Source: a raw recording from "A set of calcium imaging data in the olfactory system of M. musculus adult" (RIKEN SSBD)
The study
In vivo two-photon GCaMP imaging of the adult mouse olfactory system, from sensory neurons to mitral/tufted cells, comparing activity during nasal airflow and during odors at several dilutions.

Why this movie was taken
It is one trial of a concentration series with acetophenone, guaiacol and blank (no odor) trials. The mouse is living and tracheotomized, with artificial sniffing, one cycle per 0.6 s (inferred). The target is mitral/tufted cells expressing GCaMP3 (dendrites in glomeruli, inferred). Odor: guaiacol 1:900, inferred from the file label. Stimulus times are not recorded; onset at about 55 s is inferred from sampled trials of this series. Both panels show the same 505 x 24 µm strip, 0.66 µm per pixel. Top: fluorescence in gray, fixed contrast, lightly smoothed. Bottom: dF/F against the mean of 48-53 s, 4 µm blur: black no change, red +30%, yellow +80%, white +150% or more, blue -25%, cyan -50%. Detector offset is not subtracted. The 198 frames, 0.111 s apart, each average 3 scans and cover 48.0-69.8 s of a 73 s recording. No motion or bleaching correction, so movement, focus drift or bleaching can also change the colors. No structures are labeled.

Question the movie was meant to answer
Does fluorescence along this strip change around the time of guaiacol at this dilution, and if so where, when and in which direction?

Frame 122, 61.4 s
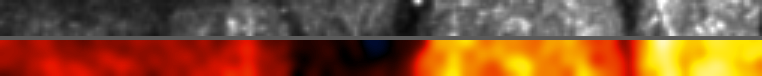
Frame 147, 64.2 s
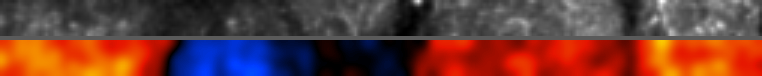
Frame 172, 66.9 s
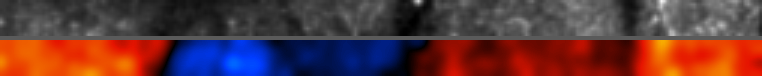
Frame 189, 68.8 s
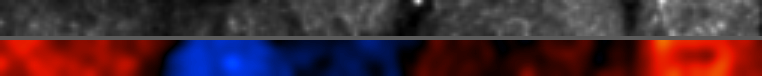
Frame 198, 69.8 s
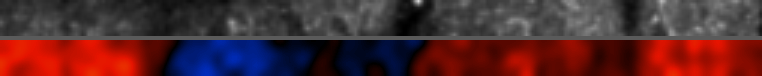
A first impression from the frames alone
Neighbouring domains swap sign across a sharp border within about half a second and stay swapped. Frames: the farther left domain goes from about +45% pulses to about -20% between about 61.3 and 62.3 s, while the adjoining far left jumps from about +20% to +45-50%. The border stays in the same place during excitation and suppression, and both states last more than 7 s, well beyond a brief indicator decay. Established: inverted states after odor are known in mitral and tufted dendrites. Unexplained is the near-simultaneous pairing of two neighbours, which suggests either direct opposition or two independent receptor off-responses.

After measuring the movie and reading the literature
Neighbouring smell patches flip oppositely in one trial
When a weak guaiacol odor ended, one patch in a mouse's olfactory bulb went quiet as its neighbour became more active, but this happened in only one of four odor trials, so the two patches are not shown to be a linked pair.

The linking mechanism could not be tested: there is one mouse, one trial per condition, no silencing, no glutamate signal and no odor record. What can be counted speaks against a fixed pair. The described swap, A up and B down at odor offset, occurs in 1 of 4 odor trials and not in the blank.

In that trial the late contrast is real. After weak guaiacol, patch B fell from about +40% to -21% and was still -15% at 67-69.8 s; its neighbour A rose to +46% and was still +28%. The offset steps, +33 and -58 points, are far outside anything in the blank (at most 5 and 6). The sign border stays at columns 167-169, texture is preserved and shift is one pixel or less. The display floor, color limits and blur did not produce the opposite signs, though three-scan averaging hides fine timing.

Two details need correcting. A did not swap sign: it dipped at onset, then climbed to +12% before offset with B still high. And patch C went below baseline at the same time, so more than two patches changed. The first deviations of B and A were one frame apart, which gives no order.

Across the four odor trials, A and B step in opposite directions in two, in the same direction in one, and in one A hardly moves while B recovers by 26 points. Non-adjacent A-E is opposite equally often, as is B-C. Pooled A-B correlation is -0.08. The simplest account, about 70%, is independent odor- and dose-dependent responses sharing the moment of odor removal.

Some measurements go the other way. A is raised while B is suppressed in 3 of 4 odor trials, and during strong guaiacol A rises as B declines (r -0.94). Correlations across odor and after-odor time are -0.94 in weak guaiacol and -0.87 in strong acetophenone, against +0.02 and +0.89 in the other two. An inhibitory link acting only under some odors or doses therefore remains possible, about 20%.

B's airflow rhythm also shrinks when it is suppressed, from 8.1 to 3.6% of its mean after weak guaiacol and to 1.3-1.7% during acetophenone. This fits a real activity loss. Post-excitatory suppression of B and release of A are inferred.

The nearest paper opened, PMC13066794, reports inverted post-odor activity across mouse mitral/tufted glomeruli that outlasts the odor. What is left here is one adjacent example, plus an offset step in A that differs between two doses. The source paper was not found, so whether it plots this trial is unknown.

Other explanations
1. Fixed one-to-one opposition of A and B, about 5%. For: 2 of 4 trials have opposite steps. Against: 1 of 4 same direction, 1 of 4 with A nearly unchanged.
2. Conditional, odor- or dose-dependent inhibition between A and B, possibly within a wider network, about 20%. For: A raised with B suppressed in 3 of 4 trials; r -0.94 during Gua100 odor; A dips at Gua900 onset. Against: B suppressed without A in Acp2700; A climbs with B high in Gua900. Not excluded by these data.
3. Residual odor or slow clearance contributes to the raised state of A (can coexist with the best explanation; about 40%). For: A, D and E stay raised after 2 of 2 guaiacol trials. Against as sole cause: A in Gua900 is higher after offset than during odor. Odor concentration was not measured.
4. Focus shift, motion or bleaching, under 3%. Texture stable, shift 1 px or less, opposite signs, blank flat.
5. Airflow or valve artefact, under 3%. Blank has dips only (B -5 to -7%, D -4 to -7% during 55.4-61 s).
6. Projection, averaging or excerpting, under 3% for the sign change. This is a single plane, not a projection. Averaging 3 scans limits timing and 4 µm blur softens the border. Color limits clip at most 1.4% of pixels and almost none at the bottom; post-odor gray in A and B is not at the floor. Fixed contrast and unsubtracted offset make percentages non-absolute. The excerpt ends at 69.8 s, so recovery is unseen.

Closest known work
Nearest opened: PMC13066794 (passages read). Mouse mitral/tufted glomeruli, four odors including acetophenone: ON responders are suppressed after odor, other glomeruli become active, and the inverted pattern outlasts the odor. Same: persistent suppression and activation after odor. Differs: population vectors, no artificial sniffing; no adjacent-pair analysis in the passages read. Left as new here: only an example at one visible border, with A's offset step differing between two guaiacol doses (one trial each).
PMC6397952 (opened, passages): a subset of mitral/tufted cells responds to concentration decreases. Differs: spikes, no neighbouring glomeruli.
PMC8059884 (opened, passages): suppressive mitral/tufted calcium responses nearly always come with reduced glutamate. Bears on mechanism; does not test this pair.
PMC11908152 (not opened, abstract opening only): varied concentration responses in mitral/tufted glomeruli.
PMC3578271 (not opened, abstract opening only): juxtaglomerular cells code odor onset and offset; different cells.

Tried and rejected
- Fixed push-pull pair: not supported (2 of 4 opposite, 1 same, 1 with A nearly unchanged). A conditional link is not rejected.
- Is adjacency special? Opposite steps in 2 of 4 trials for A-B, 2 of 4 for A-E, 2 of 4 for B-C.
- Which turns first: one frame apart, unresolved.
- Drift or focus: a registration call failed on a library argument and was replaced by a shift search with a positive control; a 4 px shift imposed from a -1 px start read 3 px.
- Gray-panel percentages are inflated by an unknown floor; decoded dF/F was used.
- Display floor or color clipping as cause: rejected.
- Fixed B-C antagonism: r -0.95 and -0.99 in acetophenone, +0.93 and +0.82 in guaiacol, so not fixed.
- Against my reading: r -0.94 between A and B during Gua100 odor, and A raised with B suppressed in 3 of 4 odor trials.

